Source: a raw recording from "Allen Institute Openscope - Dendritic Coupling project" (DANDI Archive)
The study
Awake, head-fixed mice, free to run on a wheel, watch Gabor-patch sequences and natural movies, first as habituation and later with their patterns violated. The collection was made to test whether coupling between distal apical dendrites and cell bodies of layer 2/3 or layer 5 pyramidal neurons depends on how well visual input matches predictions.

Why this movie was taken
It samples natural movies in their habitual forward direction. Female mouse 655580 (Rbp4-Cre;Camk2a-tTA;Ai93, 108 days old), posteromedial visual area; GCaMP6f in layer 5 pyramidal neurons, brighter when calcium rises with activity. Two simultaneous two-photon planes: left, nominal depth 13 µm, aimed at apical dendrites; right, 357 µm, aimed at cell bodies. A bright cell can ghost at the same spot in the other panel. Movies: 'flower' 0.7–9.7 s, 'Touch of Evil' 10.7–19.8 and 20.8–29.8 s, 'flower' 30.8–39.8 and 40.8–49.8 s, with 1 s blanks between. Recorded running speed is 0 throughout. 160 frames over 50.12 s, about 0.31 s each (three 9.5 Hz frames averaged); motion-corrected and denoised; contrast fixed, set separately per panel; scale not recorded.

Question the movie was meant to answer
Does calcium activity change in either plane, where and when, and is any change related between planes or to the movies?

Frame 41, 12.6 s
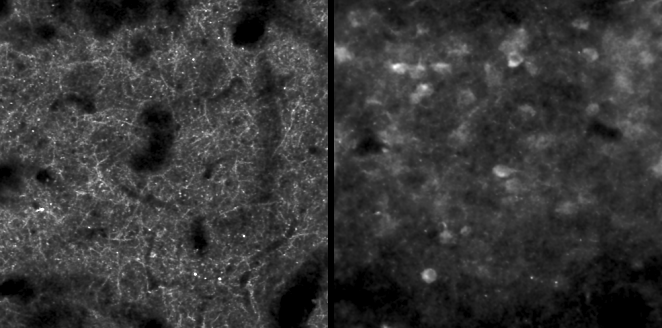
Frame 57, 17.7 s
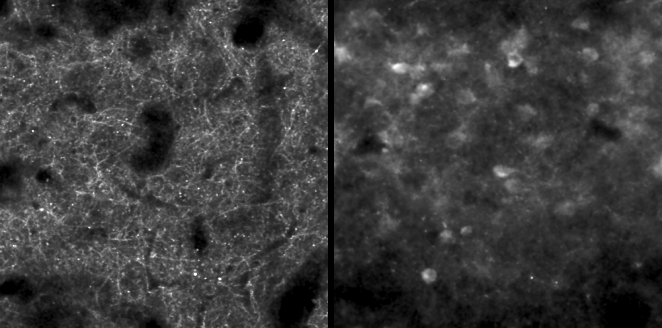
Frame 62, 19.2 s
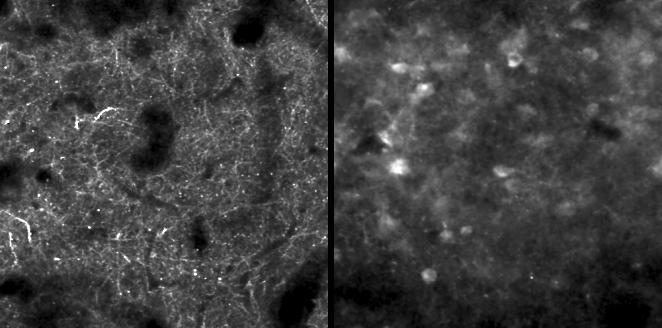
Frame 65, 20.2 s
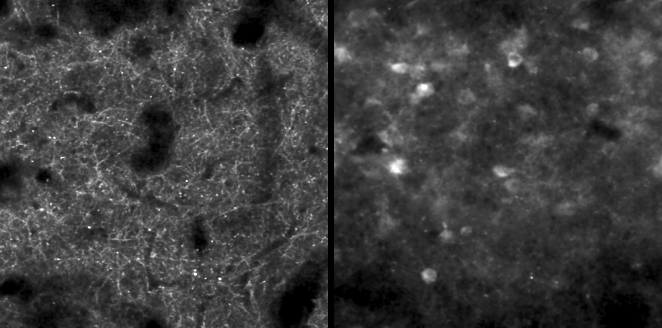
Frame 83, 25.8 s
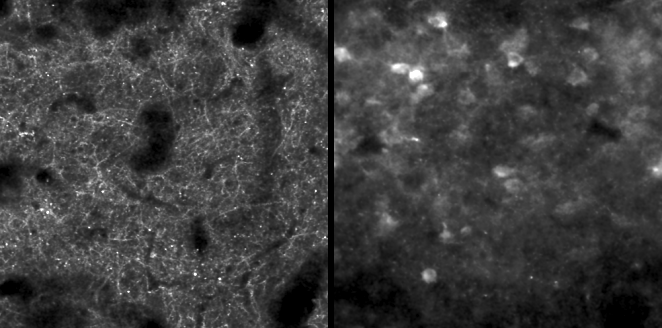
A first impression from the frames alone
A different upper-row soma is active at both switches of movie identity and quiet at the repeats. Seen in frames: this soma is strongly bright at 9.8 and 11.3 s ('flower' to 'Touch of Evil') and at 29.9-31.2 s ('Touch of Evil' to 'flower'), and stays a dim smear at 20.2, 21.4, 40.0, 41.3 and 50.1 s. The soma below the gap does the reverse: it fires near the 19.8, 39.8 and 49.8 s endings and not near 9.7 or 29.8 s. The two cells thus divide all five movie endings between them. Inference: they could belong to alternating groups linked to context change versus repetition. The first flare at 9.5 s precedes the end of 'flower', so a pure response to new images cannot explain it; known sequence, anticipation, slow alternation of network state or chance remain possible.

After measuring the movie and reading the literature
"Movie-switch" neuron does not repeat a day earlier
One deep neuron flared at both changes of movie and at neither repeat in this clip, but the day before the same neuron marked only two of four changes and often fired mid-movie, so its timing here is best explained as chance or slow internal activity.

The tests that would settle this, a session-wide count of endings and a blank-period test of alternation, cannot be run on these clips. The test that could be run went against the claim.

The first reader saw one layer 5 soma (A) flare when the movie changed identity and another (B) when it did not, and proposed groups linked to context change versus repetition. In this clip the pattern is there: A at 2 of 2 switches and 0 of 2 repeats, B the reverse, under every window and threshold tried. The flares are hundreds of raw units against noise of a few. Motion is at most 0.2 px, and the other plane carries only a 5-8% ghost. But A also fires mid-movie at 3.5 s, and what follows the fifth ending is unknown. Sliding A's trace reproduces its pattern in 8.8% of shifts. Of 49 cells, 3 are switch-only; independent shuffles give p 0.057, but shifts preserving population co-activity give as many in 17%.

The same cells were imaged one day earlier, when all four known endings were switches. A marks two of four, or one of four with stricter settings. It misses the 'Touch of Evil'-to-'flower' transition that it marked a day later, and it fires repeatedly mid-movie. B fires at full strength around that very switch. Neither marks the 39.8 s ending, so the two cells do not divide the endings. The mouse ran that day and was still on the next, so a rule confined to stillness remains possible; neither cell followed running speed.

Alternation is weak: A-B correlations of -0.12 and -0.20 are not significant, although no ending of ten recruits both. B and neighbour C rise together on both days (r about 0.5), in line with lasting V1 ensembles (PMC8376248). B tends to fire late in the movie cycle, but day 107 does not pass alone.

In other animals, one clip has 0 of 60 switch-only cells. The other has 14 of 59, above chance, but its single switch falls in a running bout.

The part of the record read reports no such result and no paper on the dataset was found. The nearest known result is sparse, gain-variable episodes during natural movies in V1 (PMC8397750). Three-frame averaging and denoising blur onsets to about 0.3 s, but could not create the flares; the short excerpt, with four classifiable endings, is what makes the coincidence easy. That internal or arousal fluctuations drive these two cells is inference; it was not tested.

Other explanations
1) Switch cell/repeat cell: about 3%. For: 2 of 2 and 0 of 2 here. Against: A 2 of 4 and B 1 of 4 at switches the day before; A's flares at 9.1 and 29.6 s precede the new movie.
2) Anticipation of a known next movie: about 1%. For: A rises before 'flower' ends at 9.7 s. Against: next-movie order varies between the clips (record); A misses the same transition a day earlier.
3) Internal alternation between groups: about 7%. For: B and neighbour C (x 88, y 90) co-fluctuate on both days (r 0.50, 0.51; none of 140 shifts as high); A-C r -0.25, low-side p 0.014 here; no ending of 10 recruits both A and B. Against: A-B r -0.12 and -0.20, p 0.26 and 0.10; A-C p 0.07 on day 107; disjointness on day 107 alone has chance 3/10 (my arithmetic). C on day 107 is a small spot identified only by registration. No blank or spontaneous period was available to test alternation.
4) Movie content: about 3%. Against: the second 'Touch of Evil' lacks A's 11.3 s flare and later 'flower' showings lack its 9.1 s flare.
5) Population state: contributory. 18 of 49 cells have onsets around the 29.8 s ending (window median 5, 95th percentile 13), so A's second flare belongs to a broad event.
6) Acquisition or processing artefact: under 1% for the flares. Averaging three frames and denoising limit onset timing to about 0.3 s, so whether A's 29.6 s rise precedes the 29.8 s movie end is unresolved. Excerpting matters most: a 50 s clip leaves only four classifiable endings.
Side lead: B is active late in the movie cycle on both days; pooled p 0.009 is post hoc and day 107 alone gives p 0.30.

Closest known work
Nearest: PMC8397750 (opened, passages): mouse V1 L2/3 cells respond to a repeated natural movie with sparse episodes, precise in time and unstable in gain. Same: sparse flares during natural movies, varying between presentations. Differs: V1, L2/3, many repeats; its passages do not treat switch versus repeat endings. Nothing is left as new, because the switch/repeat rule did not repeat.
PMC8376248 (opened, passages): V1 L2/3 ensembles, about half stable over weeks. Same kind as B and C co-active over two days. Differs: layer, stimuli.
PMC11787536 (opened, passages): omissions trigger task-independent signals in VIP and excitatory cells. Differs: trained task, omissions, no movie boundaries.
PMC10860604 (opened, passages): pattern violations in V1 somata and dendrites. Differs: Gabor sequences.
PMC10192216 (opened, passages): data descriptor, V1 somata and dendrites over days.
PMC9177147 and PMC10203305 (abstracts only): human cortical responses at movie boundaries and film cuts. Differ: species, method.
No paper showing an L5 PM cell divided by switch versus repeat was found in the searches made.

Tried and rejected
Motion, duplicate frames and local glow do not explain the flares. I first judged from the plot that the other plane showed no matching flare; measuring it revealed a faint ghost of 5-8%, which does not change the reading. A population-wide switch response fails: onset counts at endings are 5, 5, 18, 6 here and 2, 7, 4, 7 the day before, when all four are switches. rec_15984266's 14 of 59 switch-only cells beat independent shuffles (mean 4.8) and whole-population shifts (0.7%), but running reaches 13-16 cm/s at about 28-32 s around its only switch; this goes against my reading and is confounded, not refuted. Cell C on day 107 was first misplaced and corrected by local registration. Window and threshold choices were varied. rec_15984586 was not opened (no movies). Not runnable here: session-wide classification of endings, blank-period alternation, and pupil or face regressors.

